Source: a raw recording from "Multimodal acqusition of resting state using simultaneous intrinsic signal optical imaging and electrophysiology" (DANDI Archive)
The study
The sensorimotor cortex of two anesthetized squirrel monkeys was recorded at rest over 35 sessions, with intrinsic signal optical imaging and a 32-channel linear electrode array running together, so that spontaneous blood-related fluctuations can be compared with local neural activity.

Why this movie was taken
It is one session of that collection, not chosen for its content. Adult male monkey W, array at a somatosensory site, no stimulus. Left: still vessel reference image, contrast-stretched and repeated in every frame. Right: label-free reflectance change at 630 nm; mid-gray is no change, darker usually means more deoxygenated hemoglobin, brighter less. This is a slow, indirect sign of neural activity and does not resolve single cells. Harsh black-and-white speckle is likely glare, the electrode or noise. The clip is an excerpt (raw frames 1281-1600 of 1810, 2 per s, pairs averaged): 160 frames, 1 s apart, 0-159 s. The data were already processed by the authors, apparently filtered to slow fluctuations; 0.7 px smoothing was added, with fixed contrast of -0.049% to +0.049%. No motion correction was added. Scale not recorded; the view may be rotated or mirrored. The electrode signals are not shown.

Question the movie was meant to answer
Does reflectance change over the cortical surface at rest, and if so where, when and in what spatial pattern?

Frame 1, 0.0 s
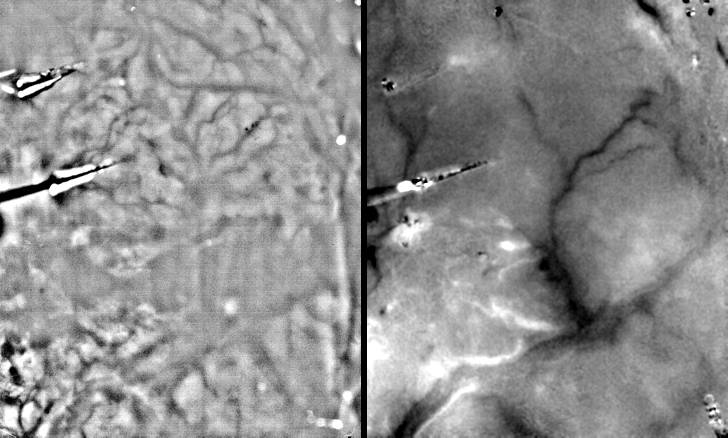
The sensorimotor cortex is resting under anesthesia, yet its blood is not evenly oxygenated. Neurons and astrocytes here draw oxygen from a capillary bed fed by pial arteries that dive into the tissue, and venules return the deoxygenated blood to surface veins. In other work, local firing first raises oxygen use, then dilates arterioles, so that inflow usually overshoots demand and washes out deoxyhemoglobin over seconds. Vessel tone also oscillates slowly by itself, and breathing, blood pressure and arousal add brain-wide swings. With no stimulus, the experiment asks how these influences pattern the resting cortex.

At this moment, a branching set of surface vessels converging on a thick trunk is darker than its baseline, consistent with veins carrying more deoxyhemoglobin or holding more blood. The tissue in the crook of this tree is slightly brighter, so vein and parenchyma are not in step. Below the electrode, a broad territory is brighter still, probably with less deoxyhemoglobin, and thin bright vessels cross it toward the dark junction. These may be tributaries carrying better-oxygenated blood or arteries; slight vessel movement could also produce such sharp streaks. A single frame cannot show whether this pattern is rising, fading or travelling.

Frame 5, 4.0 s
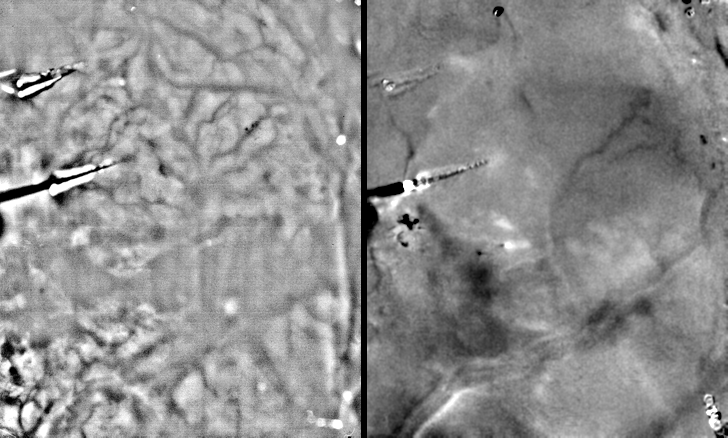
The resting cortex is reversing its oxygenation pattern within a few seconds, and veins and tissue are moving in opposite directions. The territory below the electrode loses its brightness, and by 2-3 s separate patches within it darken and keep deepening to 4 s, so deoxyhemoglobin or blood volume is probably rising there. These patches are blotchy rather than vessel-shaped and grow in place, which points to the capillary bed. Arterioles may be constricting, or local neurons using more oxygen; reflectance alone cannot say which.

Meanwhile the venous tree pales, most completely along its curved limb, while remnants at the junction stay dark. Better-oxygenated blood may be reaching these veins after leaving the tissue, but a fall in venous volume would look similar. The thin bright vessels fade smoothly with their surroundings, making abrupt movement a less likely explanation for them. Tissue around the electrode tip changes far less, so the visible change is local. A brain-wide swing could still accompany it: the field's average barely moves in this recording, so any shared part has probably been subtracted, and that step by itself can make regions look opposed (PMC3709423).

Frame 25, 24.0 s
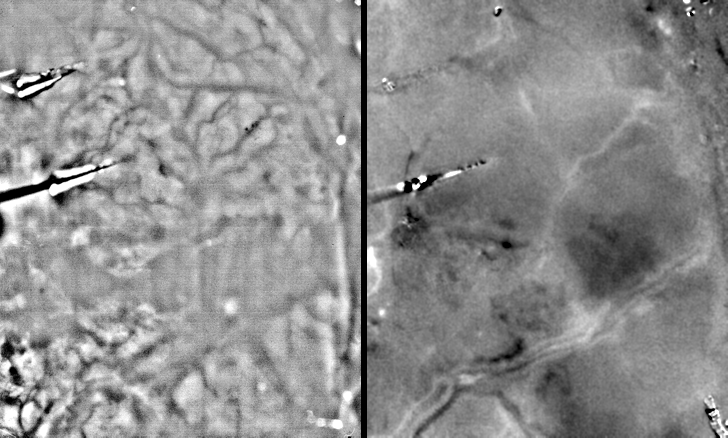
The resting cortex is cycling through local oxygenation changes, each compartment on its own schedule. Below the electrode, the patches deepen until about 7 s, then largely fade by 14 s, so that rise in deoxyhemoglobin or blood volume was transient. Tissue in the crook of the venous tree stays bright until about 14 s, becomes neutral, then darkens in place from 21 to 24 s. Its broad, vein-bounded shape points to the capillary bed rather than a single vessel.

The earlier paling of the curved limb was only temporary: it darkens again by 14-17 s, then turns bright by 24 s, whereas the trunk brightens sooner. Vein and enclosed tissue have thus swapped their opening polarity. Veins may be carrying away blood oxygenated during the tissue's earlier bright phase, or they may be losing volume. Slow arteriolar vasomotion or shifting local activity could drive this, though temporal filtering can exaggerate rebounds. Paired light and dark edges along the trunk suggest small calibre or position changes too.

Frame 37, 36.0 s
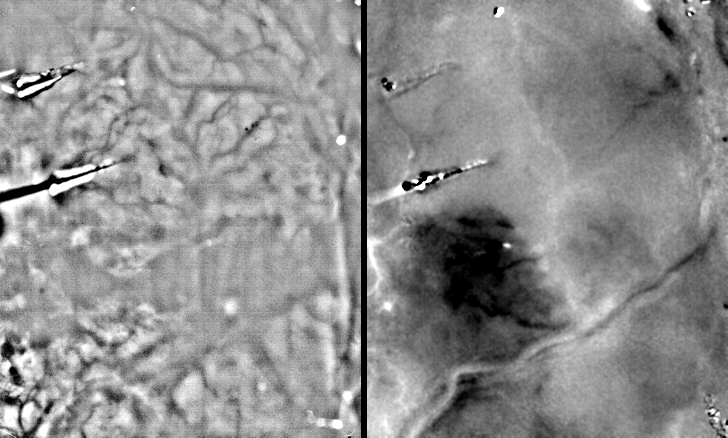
Tissue below the electrode enters a second, stronger rise in deoxyhemoglobin or blood volume, roughly 30 s after its first. Its margin facing the crook is first bright, peaking around 28-30 s along a short vessel and the adjoining tissue. Thin vessels leading toward the venous junction then darken at 30-32 s, just before or as patches appear between them, and by 36 s these merge into one intensely dark territory. If these are venules, they are probably draining the least oxygenated part of the bed. Reduced arteriolar inflow or greater oxygen use could explain the darkening, but the early vessel change also allows a volume effect.

The crook follows a different schedule: its dark tissue recovers by about 30 s. The curved limb peaks at 26-28 s, fades, and its far end darkens by 34 s, with surrounding tissue darkening by 36 s. The same territories are thus re-engaged out of step. That shows local vascular or neural differences, but cannot exclude a swing shared by the whole field, since any such component has probably been subtracted.

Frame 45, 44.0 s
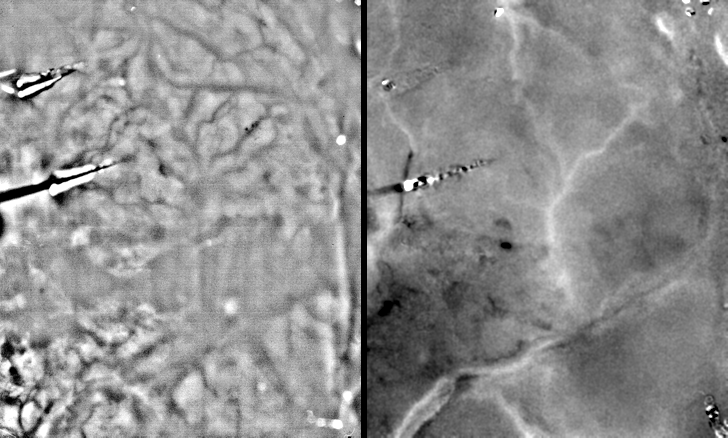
The intensely darkened territory below the electrode is now recovering, so its second rise in deoxyhemoglobin or blood volume was also transient. It holds near its peak until 37 s, weakens clearly by 39 s and is mostly gone by 43-44 s, a decline about as quick as the first one. Renewed arteriolar inflow or falling oxygen use could cause this. Recovery is uneven: the side facing the venous junction clears first, while a small focus on the far side darkens from about 40 s.

The vessel tree brightens as that bed darkens and recovers, and the change runs outward from the limb. The limb and one branch beyond the hub are already pale at 37 s. A second branch, still dark then, turns bright from its hub end at 38-40 s and along its length by 41-42 s. Adjacent tissue remains dark until about 41 s, then also fades toward neutral. Local tissue oxygenation therefore did not visibly lead the vessel, which weakens the simple washout explanation for this cycle, and an outward order is not what blood draining toward the trunk would give. Falling vessel volume or oxygenated blood from elsewhere is possible. If this limb is instead arterial, constriction could brighten it while starving nearby tissue. The tissue beyond the trunk darkens last, by 44 s.

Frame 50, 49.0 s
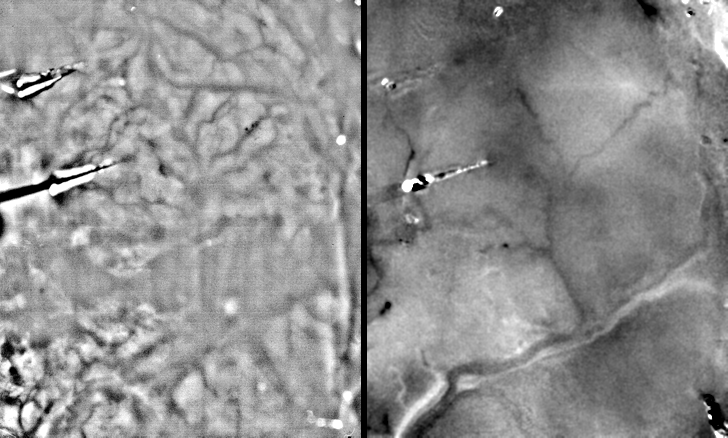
Tissue below the electrode does not stop at recovery but swings past baseline, so deoxyhemoglobin or blood volume there is now probably low. Its last dark part, on the far side from the venous junction, clears by about 47 s, and the side facing the junction, which cleared first, is brightest by 49 s. This resembles inflow exceeding demand, although temporal filtering can exaggerate such a rebound.

The curved limb reverses again: it fades from 45 s, its far segment is dark by 47-48 s, and the part nearer the junction follows by 48-49 s. Tissue around the far end brightens from 46 s, before that segment darkens, so locally deoxygenated outflow is a poor explanation. A vein filling with extra blood, or an artery dilating to supply these beds, fits better.

Inflow is not rising everywhere: tissue between the electrode tip and an upper branch darkens from 46 s, and tissue beyond the trunk stays dark. Neighbouring territories remain out of step.

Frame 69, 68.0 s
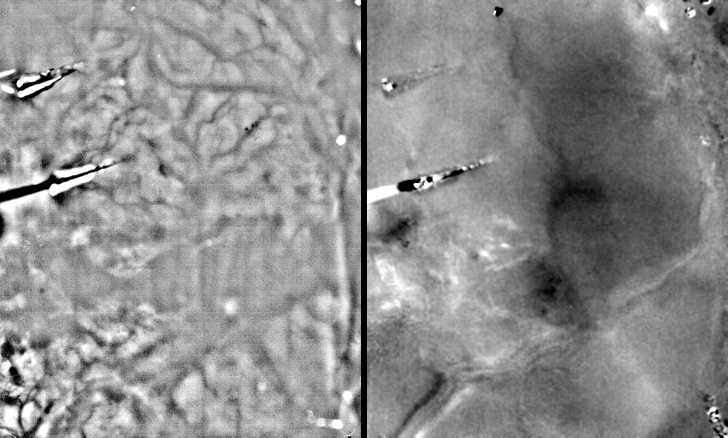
The branching vessel tree and the tissue it borders keep cycling, but no fixed relation holds between them. The tree darkens along its curved limb at 52 s, nearly vanishes by 58 s, then darkens again at 62-65 s, down to fine branches radiating from a hub beyond the electrode tip. Such coordinated change suggests shared shifts in vessel volume or oxygenation. The crook brightens slightly after the first darkening, yet darkens broadly by 68 s after the second, together with tissue farther along the tree. Simple arterial dilation followed by washout therefore fits only the first cycle, so the tree's identity remains open.

Below the electrode, the rebound dims around 55 s, then renews, strongest near 62 s, so deoxyhemoglobin or blood volume probably falls again. The short vessel facing the crook swings from dark at 52-55 s to bright at 62-65 s. By 68 s a dark focus appears beside the limb while tissue near the electrode tip, dark at 55-58 s, has recovered, again suggesting local control.

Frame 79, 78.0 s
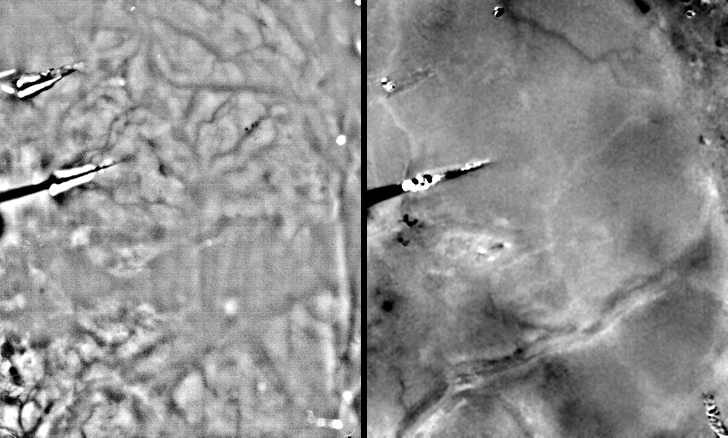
The deoxygenated or blood-filled state of the crook is ending, and the draining vessels change as it does. The crook stays dark until about 70-71 s, with a sharp edge along the upper limb against the tissue near the electrode tip, suggesting that neighbouring vascular beds are regulated separately. It then clears first near the venous junction, and mostly by 75-76 s, leaving a faint patch farther out. The focus beside the limb peaks at 69-71 s and is largely gone by 75 s; its tiny dark points may be venules leaving the cortex.

As the tissue recovers, the trunk gains a dark strand from 73 s, and fine branches joining it darken by 75-78 s, as does a separate thin upper vessel. This order fits deoxygenated blood being flushed from tissue into veins, but the bright strand beside the dark one equally allows a calibre or position change, or a neighbouring artery. Tissue beyond the trunk darkens in separate parcels, one already darkest at about 72-73 s and recovering, the other deepening up to 78 s, so recovery is not shared. Below the electrode, a bright core persists while tissue toward the trunk darkens, splitting that territory.

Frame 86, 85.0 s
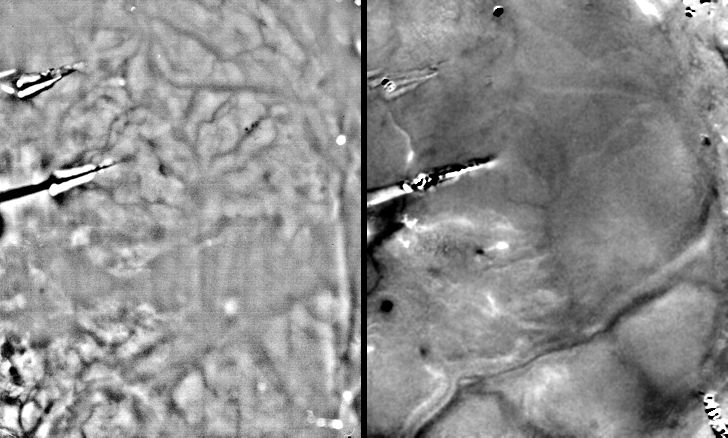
The oxygenation rebound below the electrode now moves through its territory rather than ending everywhere at once. The bright core strengthens to about 82 s, including the short vessel facing the crook, then its interior dims by 83-85 s, leaving a bright rim and dark points that may be penetrating vessels. Meanwhile the dark tissue toward the trunk recovers, and small vessels there brighten. Deoxyhemoglobin or blood volume is thus probably rising in the core while falling next door, as staggered arteriolar control or local activity could produce.

Tissue beyond the trunk also recovers, brightening from 82 s into parcels separated by darker bands, perhaps veins bounding separate capillary beds. Around the electrode the opposite occurs: tissue darkens broadly from 82 s, the thin vessel arching past the tip loses its brightness, and fine branches at the hub darken by 84-85 s.

The trunk's several strands resolve into a pale band beside one dark edge. This favours a calibre or position change and weakens the idea of simple venous flushing.

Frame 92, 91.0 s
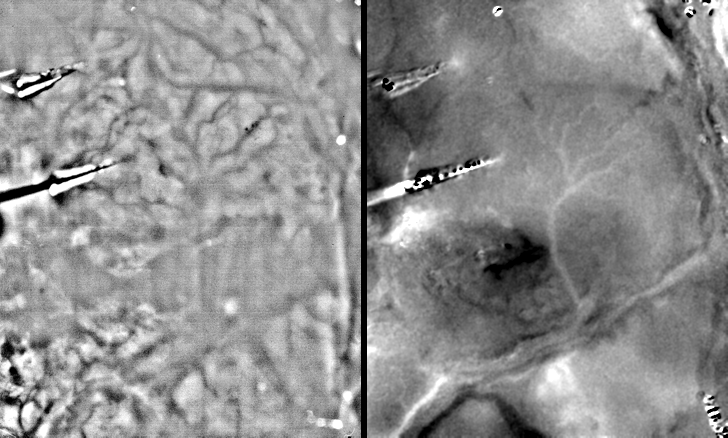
Tissue below the electrode enters a third rise in deoxyhemoglobin or blood volume, spreading into the bed from the limb side. A forked pair of thin vessels reaching toward the curved limb is the first thing to stand out, from 86-87 s, and is intensely dark by 88 s. Tissue right beside the fork darkens at the same time but less deeply; the wider bed follows over about 3 s, forming a broad dark territory by 90-91 s. Vessel and neighbouring tissue start together here, so this supports the vessel-first order seen near 30 s only weakly. Venules filling with blood, or draining an already deoxygenated bed, could both explain it. The longer gap since the second rise argues against a fixed local rhythm.

Darkening also crosses the limb into the crook, then contracts by 91 s to a patch beside it, while tissue around the electrode tip and hub recovers. The limb and its fine branches brighten together from 89 s, even between darkened tissues. Local outflow is therefore unlikely to set the limb's signal. Falling vessel volume or an arterial identity fits better, but limb constriction did not visibly precede the tissue darkening, so it is a doubtful trigger.

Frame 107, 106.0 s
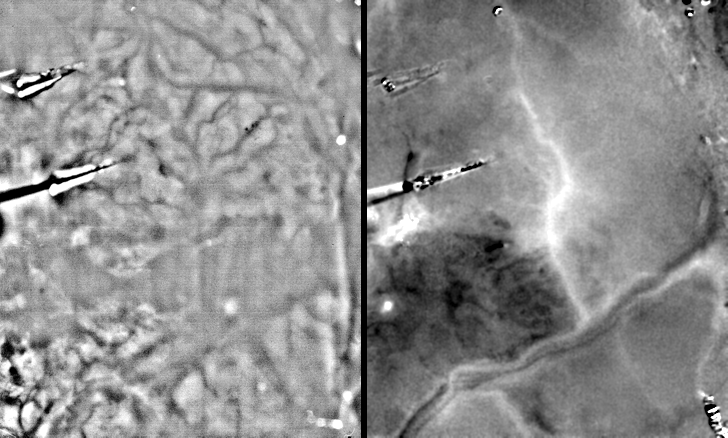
A brightening now travels along a vessel route rather than switching on everywhere at once, so part of the resting cortex's oxygenation change is carried or conducted between territories. The limb and its fine branches fade by 98 s, as a focus far beyond the hub becomes intensely bright. From there, brightness extends down a single vessel by 101 s, reaches the hub by 104 s and the junction by 106 s, while its origin fades. Better-oxygenated blood draining toward the trunk could explain this order, but so could a slow wave of arterial tone, since tissue beside the route brightens too.

Below the electrode, the third darkening clears by about 98-101 s, then a fourth begins near 104 s and spreads as blotches that stop at the limb and trunk. The forked vessels do not lead this time, weakening the vessel-first rule. Paired edges along the trunk at 96-98 s again suggest a calibre or position change.

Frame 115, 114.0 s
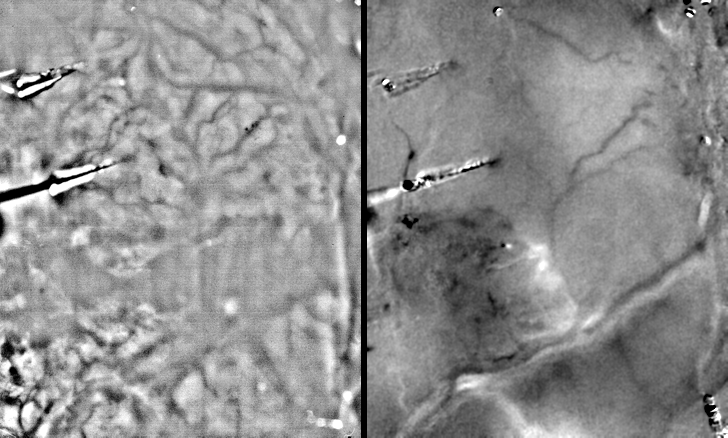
The travelling brightening finishes in the order it arrived: the limb fades at its far end by 109 s and at the hub by 110-111 s, staying bright longest near the junction. A sequential rise and fall supports a pulse that is carried by blood or conducted along vessel walls, rather than a simultaneous swing. As it passes, crook tissue next to the limb loses much of its brightness, leaving a sharp edge along the limb at 110-112 s, but it does not fall below baseline and brightens again by 114 s. Fine branches beyond the hub turn dark.

Below the electrode, the fourth darkening peaks around 107-109 s, then recovers from the limb-facing border inward. The forked vessels and a longer vessel running toward the junction stand out darkest at 109-111 s, after the tissue, as the border already clears. By 114 s the fork's limb-facing end is bright. This order fits venules draining deoxygenated blood and then fresher blood, perhaps as arteriolar inflow returns, though shrinking venular volume could look similar.

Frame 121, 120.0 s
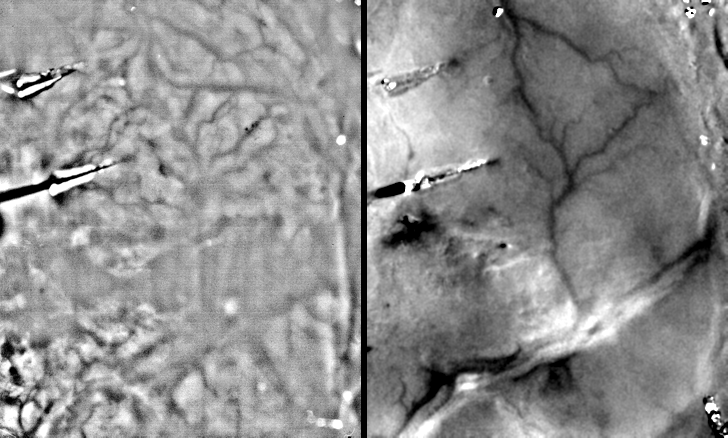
A darkening now follows the earlier bright pulse through the same tree. Fine branches beyond the hub are already dark at 114 s; a segment of another branch darkens from 115 s and is most intense near 118 s. The hub and limb follow and are still deepening at 120 s, with the stretch nearest the junction behind the rest. This branch-to-limb order favours the limb being a vein draining toward the trunk. The same branch, however, also darkens outward from that segment toward its far stem, so the change is not a one-way pulse. Tissue flanking that branch darkens from 115-116 s, and the whole area between branches by 119-120 s, so deoxygenated blood is probably leaving these beds. Conducted arterial dilation could also travel this way, but should brighten the tissue.

Recovery below the electrode spreads inward from the limb-facing border, and tissue on the opposite side of the shaft brightens strongly from 117 s. One patch beside the shaft instead turns intensely dark, but the shaft itself flips from bright to dark at 115-116 s, so slight movement or glare may contribute. Dark edges growing beside the trunk's bright band again suggest a calibre or position change.

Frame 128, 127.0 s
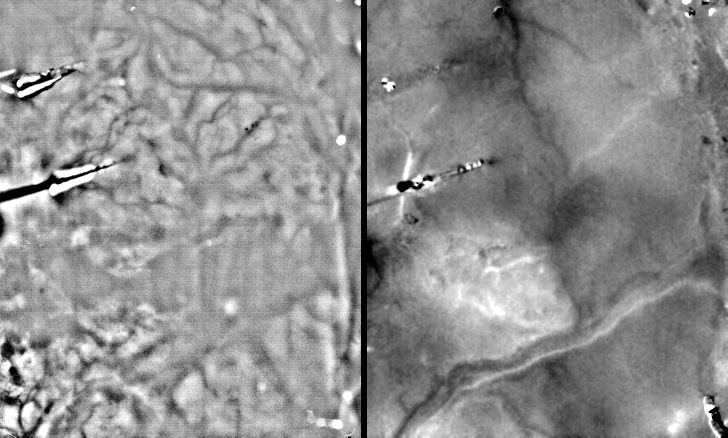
The tree's darkening passes unevenly, branch by branch, which still fits veins draining several beds. The branch that joins the hub from the far loop is darkest near 121 s and the limb near 123-124 s. The far end of that branch clears first; by 124-125 s its hub-side stretch and the limb remain dark, and the limb weakens through 126-127 s. A faint bright line then follows in the branch, perhaps fresher blood entering. The other main branch, running from the hub to a second trunk-like stem, does not clear: it is still dark at 127 s. A thin vessel between the far loop and that stem clears from the loop end, so blood from this bed may drain two ways. Tissue between the branches brightens too, whereas a diffuse dark patch at the hub outlasts the vessel, probably deoxygenated capillary bed.

Below the electrode, recovery becomes a rebound: brightness fills the territory up to the limb, including its short vessel, while tissue across the shaft loses brightness. The patch beside the shaft vanishes as the shaft signal changes abruptly, strengthening a movement or glare explanation. The trunk becomes paired dark and bright strands, again fitting calibre or position change.

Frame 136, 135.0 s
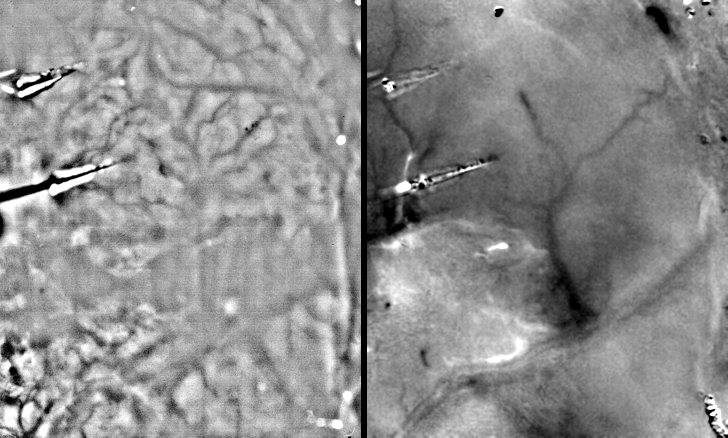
The tree now darkens with its order reversed, which weakens my reading of the limb as a vein carrying pulses toward the trunk. The bright line in the branch beyond the hub strengthens to about 130 s, together with the tissue around it, but no comparable brightness follows down the limb. Instead, the limb darkens beside the junction from about 130-132 s, more strongly toward the hub by 134 s, and the branches beyond follow at 135 s. The offset is small: the same stage of darkening reaches the branch only 1-2 s after the junction. Conducted arterial dilation could spread this way, against the flow in a draining vein; so could veins filling back from the trunk, whose paired strands fade into a diffuse dark band. Staggered local drainage is also possible, because the strip of tissue beside the lower limb darkens with it.

Below the electrode, the rebound peaks around 129 s and then retreats, first beside the darkening limb. Deoxyhemoglobin or blood volume is probably rising there in tissue and vessel together, while brightness persists along the trunk-facing edge. The short vessel fades with its surroundings, but the compact spot beside it stays bright and may be glare.

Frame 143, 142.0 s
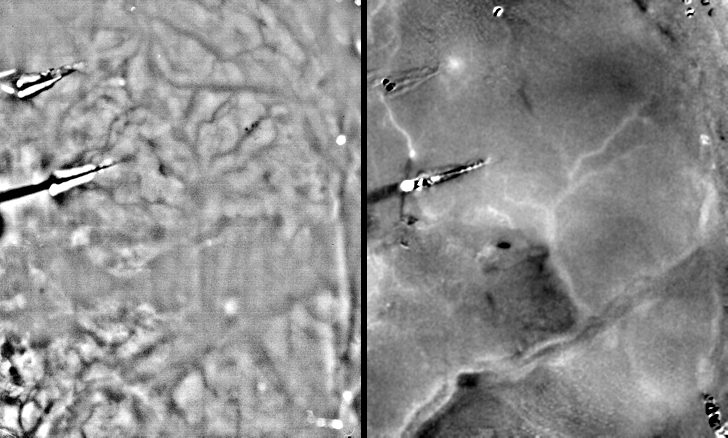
The tissue beside the limb enters a fifth rise in deoxyhemoglobin or blood volume, while the tree reverses on a separate schedule. Below the electrode, darkening spreads from the limb and junction into the bed, is most intense around 138-139 s, then widens and weakens by 142 s as the rebound around it fades. Crook tissue next to the limb is also dark at 137-139 s, though less so. It clears by 141-142 s while the bed stays dark, and only then does the limb form a sharp border between them. The two beds thus share the rise but recover separately.

The tree's darkening completes its junction-to-far-end order: the branches beyond the hub are darkest at 137-138 s, the limb clears by 140 s, and the far loop lingers last. Hub, branch and limb then brighten almost together by 141-142 s, although tissue at the branch's far end is darkening and the bed beside the limb is still dark. Locally drained blood cannot easily explain that contrast; shrinking vessel volume or arterial constriction fits better, leaving the limb's identity unsettled.

The compact spot flips to dark by 140 s, so steady glare alone is unlikely; movement or a small vessel could explain it. The trunk's paired strands also return.

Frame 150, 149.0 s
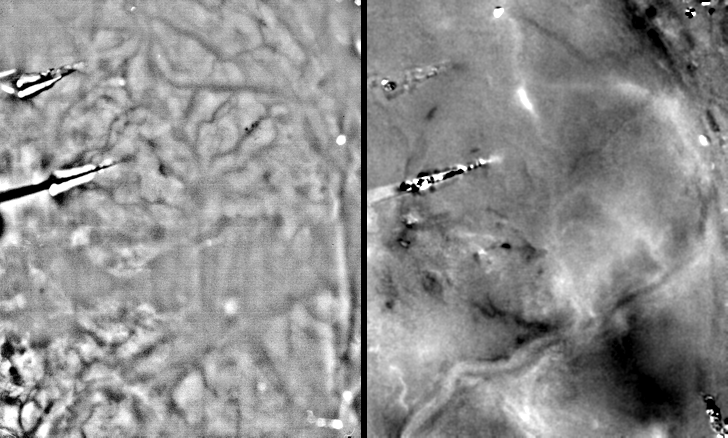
The fifth deoxyhemoglobin or blood-volume rise below the electrode shifts before it ends, and small vessels again outlast the tissue. Tissue beside the limb pales steadily from 140 s, but tissue toward the trunk deepens until about 146 s; the bed then breaks up and is near neutral by 149 s. A dark branching vessel beside the trunk is darkest at about 148 s and persists to 149 s. As in the fourth cycle, this fits venules still draining deoxygenated blood.

A second bright pulse occupies the tree, but it does not repeat the path of the first. Hub, adjoining branch and upper limb peak together near 144 s, and the limb near the junction at 146 s. The branch toward the far stem comes last: an intense segment of it peaks at 148-149 s and is still bright when the hub and limb have faded. The pulse thus spreads from the hub and limb both ways, which blood carried one way cannot explain alone; changing vascular tone or volume remains possible. Crook tissue brightens mainly as the limb fades, so drainage of newly oxygenated local tissue is also a poor explanation.

Beyond the trunk, tissue darkens from about 144 s and intensely by 148 s, opposite to the crook. This shows separate control across the trunk, although it cannot exclude a shared swing, which has probably been subtracted. Electrode signals also flip by 146 s, so sharp trunk edges may include slight movement.

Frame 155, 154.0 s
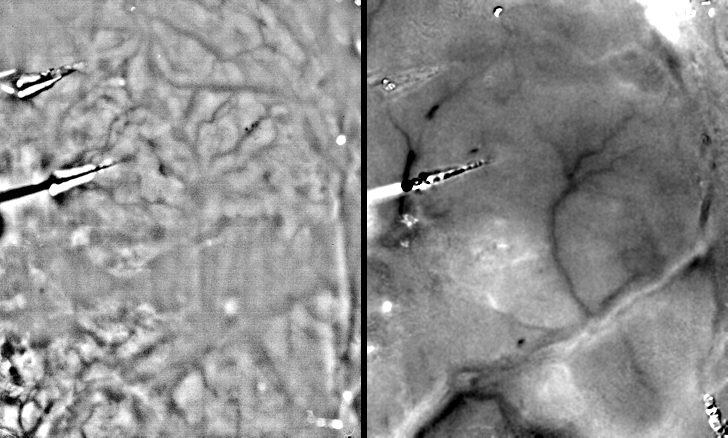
The tree darkens again behind a bright pulse, starting at the hub. A branch beyond the hub darkens faintly at 150 s close to the hub and the hub clearly by 151 s; the limb follows to the junction by 152 s and deepens to 154 s. Movement from hub to junction, as at 115-120 s, again suits a vein. Outer branches, however, darken later than the hub, so the change spreads both ways. Tissue around the hub darkens with its branches, so deoxygenated blood is probably draining from that bed, and vessel volume or tone probably contributes to the outward part.

Beyond the trunk, the intense darkening recovers within about 4-5 s, shrinking to a narrow line that is probably a venule still emptying after its capillary bed has cleared. Likewise, the dark branching vessel below the electrode fades by 153 s as its tissue rebounds, brightening up to the limb. The crook meanwhile dims. A vessel crossing the shaft darkens abruptly at 151 s as trunk edges change, so slight movement may contribute there.

